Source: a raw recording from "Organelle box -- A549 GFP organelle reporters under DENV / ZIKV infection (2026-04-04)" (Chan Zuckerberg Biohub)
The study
Live human lung adenocarcinoma cells (A549), each well carrying one GFP-tagged organelle marker, were imaged in 3D every 6 hours on a spinning-disk confocal in three conditions: uninfected, Dengue virus and Zika virus. The set forms an organelle-by-infection collection; nobody chose this recording for what it shows, and it may be uneventful.

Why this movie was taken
It is one of nine fields filmed with this marker in the Dengue well (D2); Zika (D3) and uninfected (D1) wells were filmed in the same way, one well each. Left panel: GFP-tagged EDC4, a P-body marker, as a maximum projection that may not span the whole cell depth, reduced in size, gamma 0.7, fixed contrast; the brightest parts can saturate. Right panel: label-free phase of the same field, one plane, reconstructed from brightfield. Scale 0.352 µm per pixel. There are only 5 frames, at 0, 6, 12, 18 and 24 h after the first; filming began a few hours after virus was added, dose not given. No channel reports which cells are infected. Cells can move, divide or detach unseen between frames. Bleaching, drift and focus are uncorrected. Fields of one well may overlap and are not independent replicates.

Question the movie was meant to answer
Do the EDC4 signal and the cells' appearance change over 24 h in a Dengue-exposed culture, and if so, how?

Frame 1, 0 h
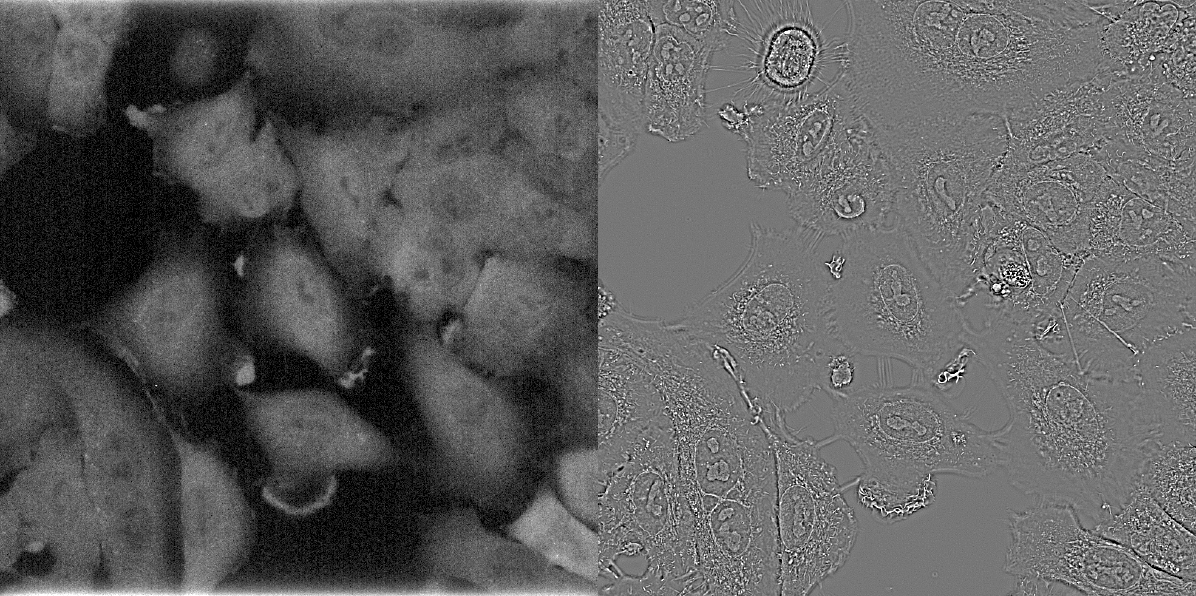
These A549 cells carry GFP on EDC4, the scaffold that links the decapping enzyme DCP2 to its activator DCP1. Together these proteins remove the 5′ cap from mRNAs, committing them to decay. In many cell types EDC4 also condenses with untranslated mRNA and decay factors into P-bodies, small cytoplasmic granules that exchange their contents with the cytosol. Dengue replicates its RNA genome on ER membranes, and other work suggests that flaviviruses interfere with P-body assembly [PMC10747610], so the experiment asks whether EDC4 redistributes as infection could progress.

At this first time point the cells look largely healthy: they are flat and spread, with intact nuclei, prominent nucleoli and granular perinuclear cytoplasm, and they form epithelial patches beside bare substrate. One cell has rounded up but stays tethered by radiating retraction fibres, which suggests mitosis, though a detaching cell could look similar; its EDC4 signal is unusually dim. At the border of the right-hand patch, a dense, coarsely granular body about 10 µm across lies over or inside a cell, beside debris. It could be cell debris being taken up, and it carries no bright EDC4-channel puncta.

EDC4 signal is weak and mostly diffuse, with only rare pinpoint spots that could be P-bodies or noise. The haze over nuclei probably includes autofluorescence and out-of-focus cytoplasm, so it does not establish nuclear EDC4. The brightest small fragments match debris in phase, not P-bodies. Filming began hours after virus addition, so this is not a pre-infection baseline.

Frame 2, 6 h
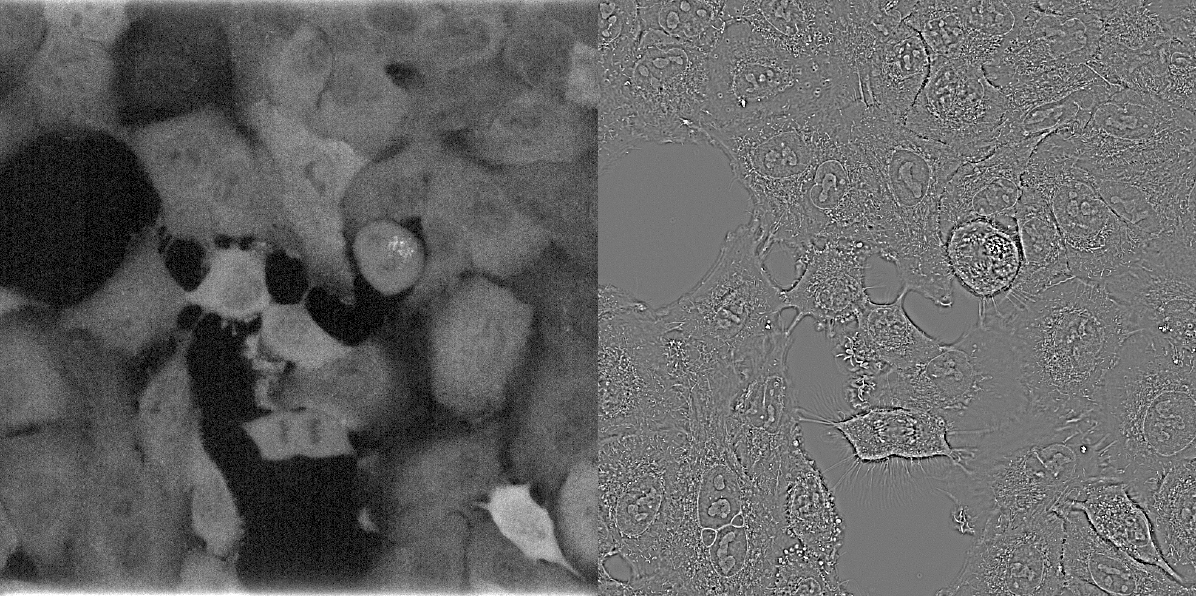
The culture is still dividing and rearranging, with no field-wide EDC4 redistribution into P-bodies. Two cells appear to be in anaphase. One, near the lower gap, is held by retraction fibres, and two parallel dark bands in its diffuse EDC4 signal, about 10 µm apart, are probably separated chromosome sets excluding the protein. The other has rounded up near the centre: two weaker EDC4-poor patches about 11 µm apart coincide with opposed fans of chromosome-like texture in phase. Where the dim rounded cell stood at 0 h there is now a flat, spread cell with the same unusually dim EDC4, so that cell probably respread, with or without dividing. Neighbouring cells have shifted and spread, closing some gaps and leaving others. The brighter, compact cells are probably thicker, so their signal need not mean more EDC4.

The central dividing cell also carries a tight cluster of bright puncta on one side, which overlies a dense granular mass like the one seen close by at 0 h. The cell probably took this body up earlier and is carrying it through division. Since P-bodies disassemble before mitosis and re-form only late in cytokinesis [PMC3534667], autofluorescent or aggregated material in that inclusion is likelier than mitotic P-bodies. This single cell does not show a Dengue effect.

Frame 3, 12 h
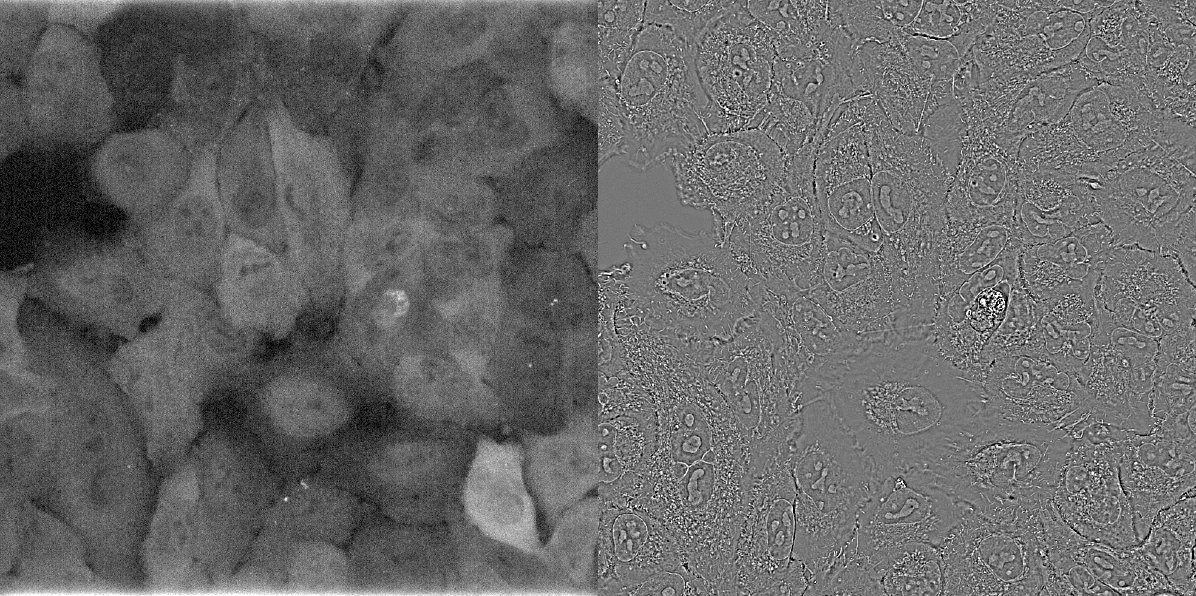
The sheet is closing over bare substrate, with no cell loss suggesting a widespread cytopathic effect. Cells have filled most central gaps, and the left gap has shrunk. One very flat cell now spans much of the lower gap; its EDC4 signal fades into the thin lamella and peaks over the thick nuclear region, as expected for diffuse protein. Both anaphase cells are gone, and their daughters probably respread here, though their identities are unproven.

The dense granular body that the central dividing cell carried now lies among flat cells, pressed against a nucleus that curves around it. That indentation suggests the body sits inside a living cell, probably a daughter that inherited it. Bright material still lines one side and looks like autofluorescent or aggregated cargo rather than P-bodies. Death of the dividing cell after 6 h cannot be fully excluded, because nothing was recorded in between.

EDC4 remains mostly diffuse. Three discrete puncta in a dim area near the right edge lie inside the cell sheet and could be P-bodies or autofluorescent lysosomes, whereas the bright specks at the lower cell margin match debris-like granules in phase. Dark nucleoli within several nuclei suggest that some of the nuclear haze really comes from nucleoplasm, possibly tagged EDC4 or background fluorescence. Neither channel shows a clear Dengue response.

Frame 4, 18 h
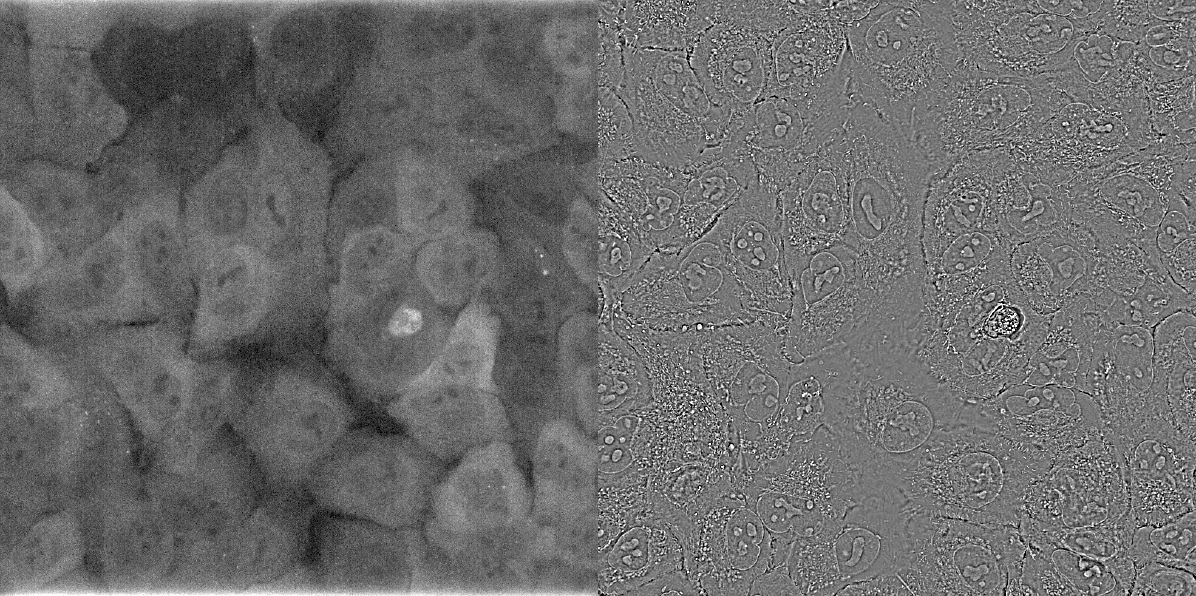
The epithelial sheet has closed: cells have migrated and spread into the left gap, thin lamellae cover most of the lower one, and no open patch of bare substrate remains. Prominent nucleoli persist in most nuclei, and no new rounding or shrinkage suggests spreading cytopathic damage. No mitotic cell is evident, but six-hour sampling could easily miss divisions.

EDC4 remains mostly diffuse. Several nuclei are slightly dimmer than their surrounding cytoplasm and contain darker nucleoli, as expected for a mainly cytoplasmic protein, though out-of-focus signal still obscures any nuclear fraction. Two discrete puncta again lie near the right edge, in the dim area that held three at 12 h, so puncta recur there although individual spots cannot be followed. One broad cell on the left now shows a loose group of fainter pinpoint spots. Its cytoplasm has become densely granular, and the two closely apposed nuclei seen there at 12 h can no longer be made out. The spots in both places could be P-bodies, but autofluorescent lysosomes are also plausible.

The granular body near the centre has become rounder and brighter but not clearly smaller. It still lies against the nucleus of a large, well-spread cell, which fits an inclusion held by a living cell, as epithelial cells can do after ingesting apoptotic neighbours [PMC7448217]; a projection cannot prove that it is inside. None of this establishes a Dengue response.

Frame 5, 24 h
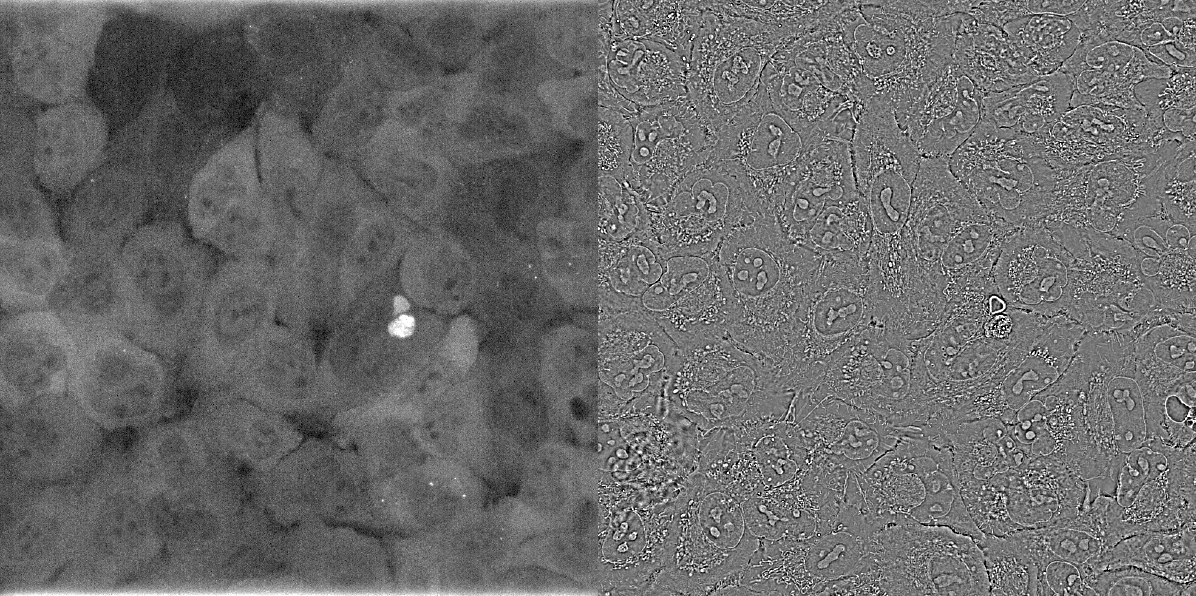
The sheet is thickening after closure: cell bodies and nuclei now occupy ground that only thin lamellae covered at 18 h. Most cells keep intact nuclei and nucleoli, so the culture shows no widespread cytopathic damage. One exception may be developing at the lower left, where a coarse, out-of-focus mass now lies at or above the sheet beside the formerly binucleate, densely granular cell. It could be that cell rounding up or a detached cell settling there; EDC4 shows nothing distinctive at the spot.

EDC4 stays largely diffuse, but one lower-right cell now carries a few discrete bright puncta where only faint specks were visible at 18 h, and a few more persist near the right edge, where puncta were already present at 12 and 18 h. Condensation of EDC4 with untranslated mRNA could produce them, though autofluorescent lysosomes remain possible, and a handful of spots in a few cells does not establish a trend.

The granular body is now much brighter, partly saturating, and lies beside a smaller smooth fragment. A slowly digested, increasingly autofluorescent inclusion would fit. At the right edge, a large round compartment excludes EDC4, probably a vacuole. Flavivirus infection can cause vacuolation, but EDC4-free compartments also occur in cells of the uninfected well.

Over 24 h, this field shows growth, division and persistence of one inclusion, without a clear Dengue-linked EDC4 change. Without an infection marker, that could mean few infected cells or little response.

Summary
EDC4 links the decapping enzyme DCP2 to its activator DCP1, and in many cells it condenses with untranslated mRNA into P-bodies. In these A549 cells the tagged protein stayed mostly diffuse in the cytoplasm throughout, with darker nucleoli, while the culture grew. At 0 h, spread cells bordered bare substrate, one dim rounded cell was possibly mitotic, and a dense granular body lay over or inside a cell. At 6 h, two cells were probably in anaphase, one of them carrying a similar body that now contained bright puncta. Cells migrated, spread and probably divided into the gaps: the central ones were mostly filled by 12 h and no open gap remained at 18 or 24 h. The granular body then lay against a living cell's nucleus from 12 h and brightened through 24 h. Discrete, P-body-like puncta appeared near the right edge at 12, 18 and 24 h and in one lower-right cell at 24 h. Most nuclei and nucleoli stayed intact; at the lower left, a binucleate cell became densely granular by 18 h and an out-of-focus mass lay nearby at 24 h.

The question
The movie answers this partly. The cells' appearance changed through growth: bare substrate fell from about 15% of the field at 0 h to 2% at 12 h and none at 18 h, with no widespread cytopathic damage. EDC4 showed no clear field-wide redistribution or loss: its median display-corrected signal over cell-covered ground rose about 10% over 24 h, as it did by about 4 and 11% in two uninfected fields, where EDC4 was also mostly diffuse and gaps also closed. The few puncta could be P-bodies or autofluorescent lysosomes. A second Dengue field contained one cell with dozens of puncta, but already at 0 h and over granular cytoplasm, far more than the 3–9 P-bodies usual in mammalian cells [PMC3534667]; such a cell would have been seen here. Blebbing cells were more evident at 24 h in another Dengue field and a Zika field than here, so this field need not represent its well. Weak signal, bleaching and projection could hide small P-bodies. Without an infection marker or replicate wells, none of these changes can be attributed to Dengue.

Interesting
1. A dividing cell apparently carried a dense granular inclusion through anaphase. A similar body was present nearby at 0 h, and one lay against an indented nucleus at 12 h and brightened to 24 h. It may be an engulfed corpse that is slowly digested, with autofluorescence accumulating. Anaphase and persistence of the body are likely; uptake and the source of the brightness are uncertain. Membrane and lysosome dyes in 3D, plus an empty-channel autofluorescence check, would test this.

2. A cell near the upper left was much dimmer than its neighbours: rounded at 0 h, spread at 6 and 12 h at about half the typical signal, with two adjacent dim cells there at 18 and 24 h. They could be daughters inheriting low EDC4 expression, although migration could explain them. I am fairly sure of the dimness and unsure of the lineage. Frequent imaging with a nuclear label and EDC4 antibody staining would test it.

3. A large round compartment excluding EDC4, roughly 8–10 µm across, appeared in a cell at the right edge at 24 h. It is probably a vacuole, perhaps from macropinocytosis, stress or infection, but similar holes occur in uninfected cells. The exclusion is clear, its cause unknown. Dextran uptake, endolysosomal markers and viral antigen staining, compared across all three wells, would distinguish these.

